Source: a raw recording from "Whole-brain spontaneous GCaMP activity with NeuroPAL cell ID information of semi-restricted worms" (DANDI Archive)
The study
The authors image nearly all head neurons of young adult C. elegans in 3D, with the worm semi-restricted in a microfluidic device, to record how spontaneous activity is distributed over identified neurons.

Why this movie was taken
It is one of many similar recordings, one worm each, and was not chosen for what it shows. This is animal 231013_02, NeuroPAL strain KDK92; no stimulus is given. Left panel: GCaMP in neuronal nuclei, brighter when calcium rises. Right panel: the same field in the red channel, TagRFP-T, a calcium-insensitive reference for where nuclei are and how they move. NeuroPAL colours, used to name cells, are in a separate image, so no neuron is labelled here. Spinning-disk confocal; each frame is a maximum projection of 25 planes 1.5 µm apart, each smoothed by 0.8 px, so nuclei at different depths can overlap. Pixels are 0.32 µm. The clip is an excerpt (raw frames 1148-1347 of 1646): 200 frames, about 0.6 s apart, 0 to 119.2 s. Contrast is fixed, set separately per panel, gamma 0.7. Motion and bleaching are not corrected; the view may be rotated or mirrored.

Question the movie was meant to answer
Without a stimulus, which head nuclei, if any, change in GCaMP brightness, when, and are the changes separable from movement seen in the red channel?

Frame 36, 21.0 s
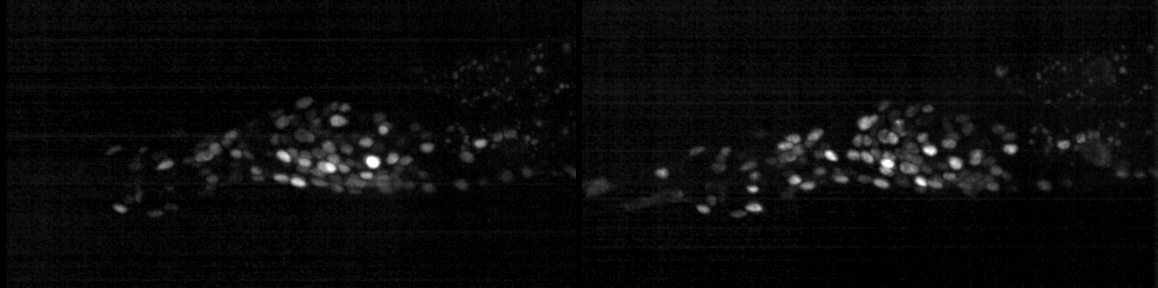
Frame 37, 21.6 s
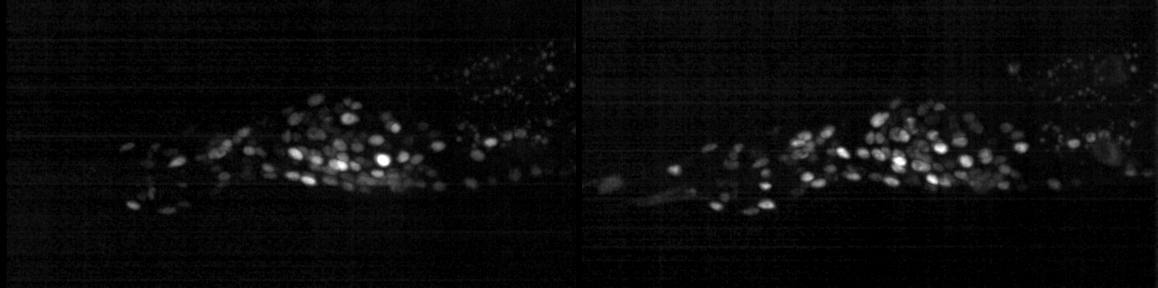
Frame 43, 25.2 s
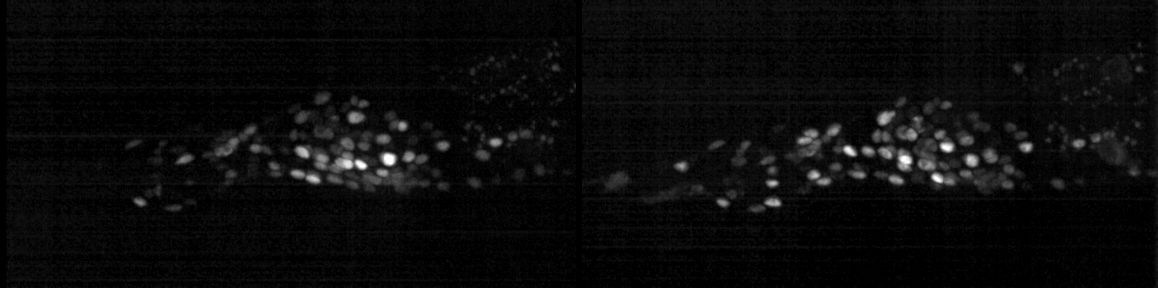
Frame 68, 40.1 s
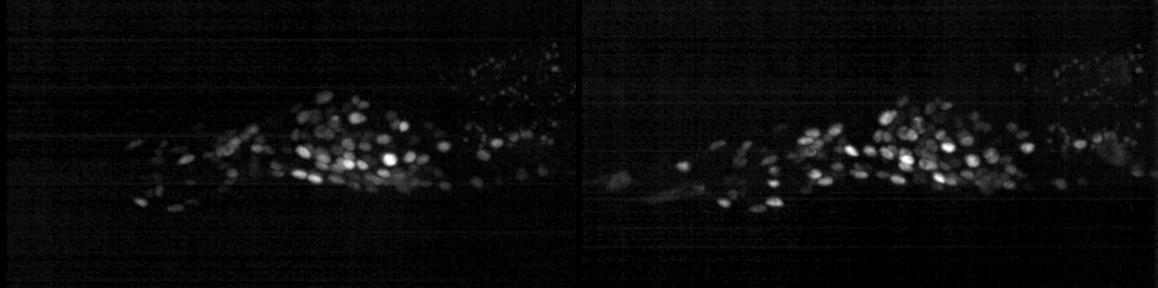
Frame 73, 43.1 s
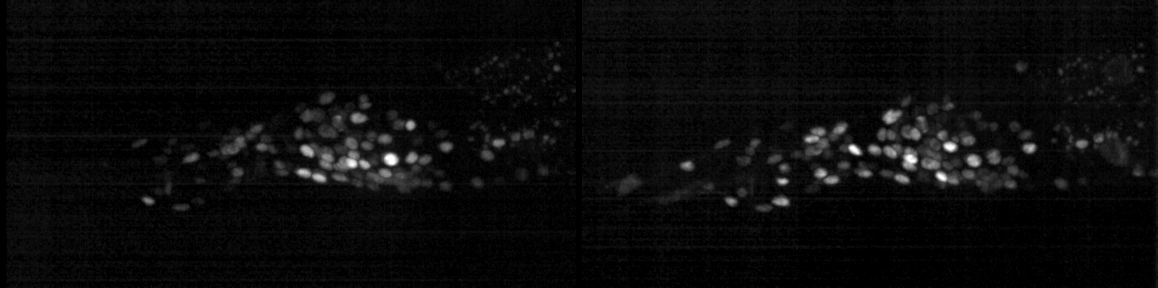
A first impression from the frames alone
Three head shortenings recruit three different sets of neurons. Seen: the abrupt whole-front pull at 21.6 s is followed by one strong riser. The 42.5-46 s retraction, which starts at the nose and spreads back, is accompanied by the persistent, anterior-edge, lateral-edge and mid-ganglia neurons. The nose-weighted shortening with sideways swing at 78-84 s is followed by gut-side, nose and rear lateral neurons, while the anterior-edge neuron falls. Inference: tailward movement alone does not specify the calcium response; the events may be different motor acts (short reversal, long reversal, turn) or the same act from different starting states. One example of each cannot decide.

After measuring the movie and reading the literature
Worm head jerks bring different, partly overlapping neurons
In one restrained worm, three tailward head movements (only two of them real shortenings) were followed by largely different groups of brightening nerve cells, but the first two shared the strongest responder of the first, and the groups differed no more than groups taken at arbitrary times.

The test that decides this finding came out against its strong form: the three neuron sets differ, but no more than sets taken at arbitrary times in the same movie.

The movements are real, yet only 2 of 3 are shortenings. At 21.6 s the head slides 4.6 um in one frame with 1% strain, the rear moving almost as far. At 42-46 s it retracts nose first with 4.6% strain. At 78-84 s it shortens 3.3% with a sideways nose swing. A blind rule finds only the last two.

The strong calcium rises are real, since red changes are far smaller. The slide is followed by one strong riser, #5. The retraction is followed by #5 again, with anterior-edge #3 and #11, #12 and #17, though #17 was already ramping. The nose-weighted event is followed 3-9 s later by #47, #13, gut-side #32, nose #25 and lateral #9.

Among 68 nuclei, 6, 10 and 5 rise by over 30%. The first two share 3, more than chance (p=0.037), so 'three different sets' fails there. The others share 2 and 1, not distinguishable from chance. Response vectors correlate at 0.12, 0.01 and -0.11 with reliability of 0.94 or better, against -0.48 to 0.42 at arbitrary times.

Further points against: red alone gives 4 'risers' at the slide, so its weak followers are not trusted. #5 is clipped through the third event, so its silence means nothing. The anterior-edge fall began about 27 s earlier and only steepens. Several nuclei rise without shortening. In favour: 17 of 38 rises fall near the two rule-found shortenings, against 7.8 expected (p=0.02).

Another worm has two matched shortenings (-9.9 and -9.5). Their vectors correlate at 0.01, but this too is inside its null, and 8 of 15 weak green risers are shared (p=0.004). It does not choose between movement class and state. Four more opened movies could not be tracked.

Could the data handling have made this? Maximum projection can overlap nuclei at different depths and may explain part of the #5 and #9 changes, not the 3- to 20-fold rises. Display clipping hides #5. The excerpt is 200 of 1646 frames, which leaves one event per class.

My account, about 60% and inferred: head shortening is a coarse output of successive reversal-like and turn-like states. Cause, direction and motor act are untested, and no cell is named. The record reports none of this. The nearest paper opened, PMC8439659, already shows neurons active in some reversals or turns but not others; what remains is a small semi-restricted example.

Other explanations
1. Different motor acts, each with its own set (about 20%). For: strains -1.0, -4.6, -3.3 and nose swing at E3; other3 matched events share 8 of 15 weak green risers (p=0.004). Against: strong risers of those matched events are mostly different (0 shared at >50%). One event per class in this movie.
2. Same act from different starting states: part of the best explanation. For: #5 already high or clipped at E3. Against: E1 and E3 kinematics are not those of E2.
3. Chance neighbours in time (about 15%). For: similarity lies inside the arbitrary-time range in both movies; rises also occur without shortening. Against: clustering near shortenings, p=0.02 in main, 0.058 in other3.
4. Motion, focus, overlap or projection artefact (about 3% for the strong risers, likely for E1's weak ones). For: red alone yields 4 'risers' at E1. Against: #3, #12, #32, #25, #47 change 3- to 20-fold in green with at most 36% red change.
5. Proprioceptive or touch feedback: not testable from timing.

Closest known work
Nearest, PMC8439659 (opened): neurons with peaks for only some instances of a motif (#24 and #110 for one set of reversals, #44 for a complementary two), with discussion of hidden differences between superficially similar acts. Left as new here: only a semi-restricted, unstimulated case with axial strain measured from nuclei.
PMC7338056 (opened passages): longer reversals more often followed by a turn; AIB ramping compared between reversals with and without turns. Differs: evoked escape, named cells.
PMC13246447 (opened passages): stereotyped sequences across reversal and turn; SAAV differs by upcoming turn. Differs: freely moving, named cells, many events.
PMC13661047 (opened passages): AVA, RME, SMDD, SMDV clusters activating in sequence in trapped, drug-quieted worms. Differs: stimulus pulses, movement suppressed.

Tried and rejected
Half-resolution strain of all six movies discarded because it drifts; only other3 redone at full resolution. A check main-movie correlations discarded (overwritten file), repeated in a check. Far-right ROIs (#49, #77, #80, #81, #92, #94) excluded: rear registration is bad before idx 26. #36 as E1 riser rejected (signal at background). E3 'fall' of #3 as a new response rejected. My earlier reading that other3 favours state over movement class is withdrawn: its correlation is inside its null and a common part exists. No neuron named; position alone is not enough.

